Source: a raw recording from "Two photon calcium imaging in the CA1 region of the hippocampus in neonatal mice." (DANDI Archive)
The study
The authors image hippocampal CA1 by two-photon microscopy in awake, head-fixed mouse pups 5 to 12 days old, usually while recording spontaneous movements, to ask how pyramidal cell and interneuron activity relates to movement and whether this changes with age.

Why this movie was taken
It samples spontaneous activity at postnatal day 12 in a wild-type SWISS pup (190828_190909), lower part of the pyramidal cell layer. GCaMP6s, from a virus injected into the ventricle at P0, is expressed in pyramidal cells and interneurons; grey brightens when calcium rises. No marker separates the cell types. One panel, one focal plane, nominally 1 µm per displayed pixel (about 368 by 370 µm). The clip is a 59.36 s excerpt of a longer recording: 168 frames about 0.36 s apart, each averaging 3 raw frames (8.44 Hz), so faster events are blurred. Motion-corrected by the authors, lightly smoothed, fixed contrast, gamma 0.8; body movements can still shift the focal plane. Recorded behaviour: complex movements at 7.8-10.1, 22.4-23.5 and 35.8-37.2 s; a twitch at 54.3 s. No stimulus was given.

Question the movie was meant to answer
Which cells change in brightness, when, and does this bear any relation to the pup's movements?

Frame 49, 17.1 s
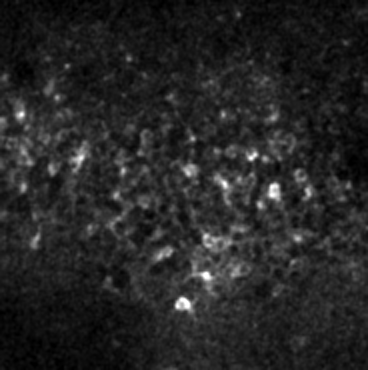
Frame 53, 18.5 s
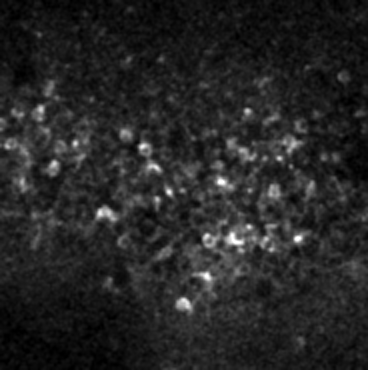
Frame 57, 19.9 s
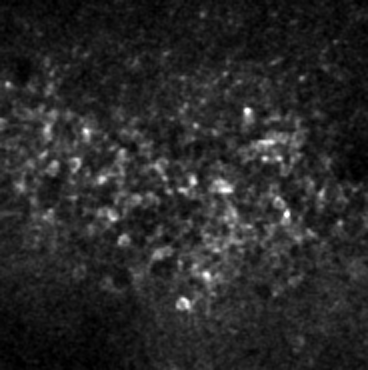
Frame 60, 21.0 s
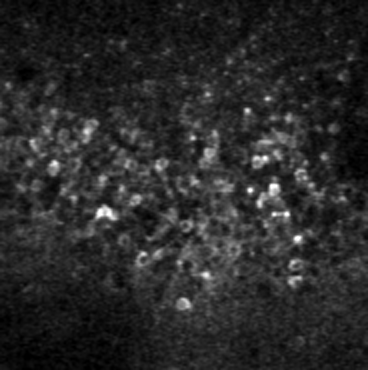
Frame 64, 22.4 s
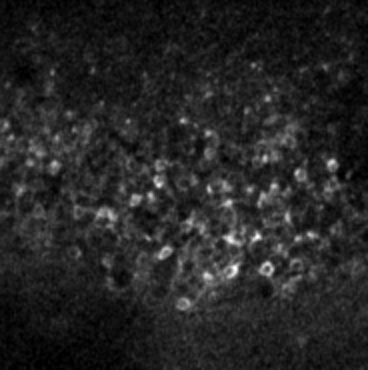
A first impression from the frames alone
Reuse between the two build-ups extends beyond the three cells in the notes. Seen: the stacked pair of rings at the lower right appears at 21.0 s and again at 54.0-54.4 s. A small soma left of centre is bright at 21.0-22.4 s and again at 54.0-55.8 s. The elongated cell beside the branched neuron is bright at 16.7-17.1, 22.4 and 50.8-54.0 s. The right-of-centre build-up cell is accompanied by the same small satellite spot at 16.7-17.1 and 53.0-54.4 s. The matching layout makes mistaken identity less likely. Inference: CA1 at this age may re-engage a fixed assembly without movement. The elongated cell is also visible at other times, and drift returning to the same depth could contribute.

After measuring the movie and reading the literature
Two activity surges share cells near chance level
In the hippocampus of one 12-day-old mouse pup, 57 of 419 detected spots lit up in both of two activity surges half a minute apart, about what chance predicts, although a small group lit up only in those two surges more often than expected.

What could not be settled comes first. The decisive tests, many surges across the full session and a z-reference, cannot be run on a 59 s excerpt with two surges. Two checks also came out against the chance reading and are given below.

The pup's CA1 layer shows two slow surges, about 15-22 s and 50-54.5 s. Both begin to decline slightly before the nearest recorded movement, so ending by movement is not shown. Of seven named structures, three (a soma left of centre, a cell right of centre and its satellite spot) fire strongly in both surges and never above half height elsewhere; four also fire at other times. The two stacked rings coincide at 21 and 54 s but also fire separately.

Across the field, 57 of 419 ROIs are active in both surges. Keeping how many epochs each ROI joins and how many join each epoch, chance gives 57.4 (p 0.60), and one ROI per 14 px gives 25 v 25.2. Recruitment order does not repeat. The same test detects re-use of cells after movements (9-14 v 36-41 s, z +5.6), less strongly with one ROI per 14 px.

Against this, ROIs active only in these two surges are in excess: 24 v 14.2 of 410, p 0.001. The excess survives altered windows and ROI spacing, and background division except at the highest threshold. Background-divided overlap is mildly above chance (38 v 29.9, p 0.03), and the pattern correlation is 0.24 without the named cells. A small surge-specific core, or cells recruited only by the largest surges, would explain this; the data cannot choose.

Processing could matter. Three-frame averaging blurs order within a surge, so the order test is coarse. One focal plane cannot exclude small axial drift: two dark landmarks argue against a shared displaced plane, a third is uninformative and slightly raised in build-up 2. The excerpt gives only two large surges. Bright neuropil may reveal dim cells, though background division does not remove the exclusive excess.

Of five other movies, one (718, P12, another pup) shows a robust overlap in one of six peak pairs; the rest are at chance or not robust.

The source paper reports synchronous events and immobility-associated cells at P12; I found no overlap test in the passages read. Assemblies at rest in adult CA1 are the nearest known result (PMC7486410). Re-use of a fixed assembly is not established here; most sharing is what two large surges give by chance, with a small unexplained remainder.

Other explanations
(1) A small surge-specific core inside freely recruited surges. For: three cells silent elsewhere, exclusive excess. Against: total overlap at chance in raw signal, excess absent at the highest background-divided threshold, no order, only two surges. About 0.2.
(2) Hard-to-recruit cells that appear only in the two largest surges, with no fixed membership. It predicts the same exclusive excess and cannot be separated with two large surges. About 0.1.
(3) Neuropil brightening reveals dim cells. For: mean field rises about 50%, rings have low z. Against: background division does not remove the exclusive excess at thresholds 10 and 20. About 0.05 as the main cause, more as a contributor.
(4) Shared displaced depth. Two dark landmarks fill in at movement shifts (0.47 and 0.69 at 8.2 s, 0.74 and 1.01 at 36.3 s) but stay 0.30-0.39 in the build-ups, as in quiet periods; against this, a third landmark did not respond to the movement shifts and is slightly higher in build-up 2 (0.27 v 0.14-0.22). Structure correlates no better between build-ups (0.59-0.63) than with a quiet frame at 6 s (0.55-0.62). Small axial drift is not excluded; no z-reference exists. About 0.05.

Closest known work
Nearest: PMC7486410 (opened in passages): adult CA1 two-photon imaging detects significant cell assemblies at rest. Same kind of question; differs in age and in 200 ms windows rather than surges of several seconds. PMC9363116 (opened in passages): same dataset and age, synchronous events and immobility-associated cells; no re-use test in the passages read. PMC12695024 (opened in passages): mouse pup barrel cortex, within-session functional-connectivity similarity; different area and measure. PMC11438871 (opened in passages): preconfigured sequences in rats, cited from P17; electrophysiology, older. PMC9640218 (abstract only): distinct CA1 assemblies recruited by ripples in mice. What is left as new: a near-chance overlap, plus an unexplained exclusive subset, between two slow surges in one P12 pup.

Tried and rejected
Circular shifting of each cell (20.5 expected) destroys the surges, so it is uninformative. Onset shuffles (z about +2) and label permutation (57 v 41.4) allow rapid re-firing. Seeds defined in build-up 1 only showed a mild excess in build-up 2 (0.31-0.37 v roughly 0.2-0.3 from most other epochs), uncorrected for rates. ROI rank correlation between build-ups is weak (0.10, p 0.03) and similar to 31-34 s (0.12). Crop strips in a check were off target for some cells and were replaced by a check. My earlier claim that post-movement cells avoid the surges is weakened: z -2.5 to -3.9 is partly forced by fixed totals, and P(build-up 1) is 0.28 for cells active after two or more movements v 0.32 for one.

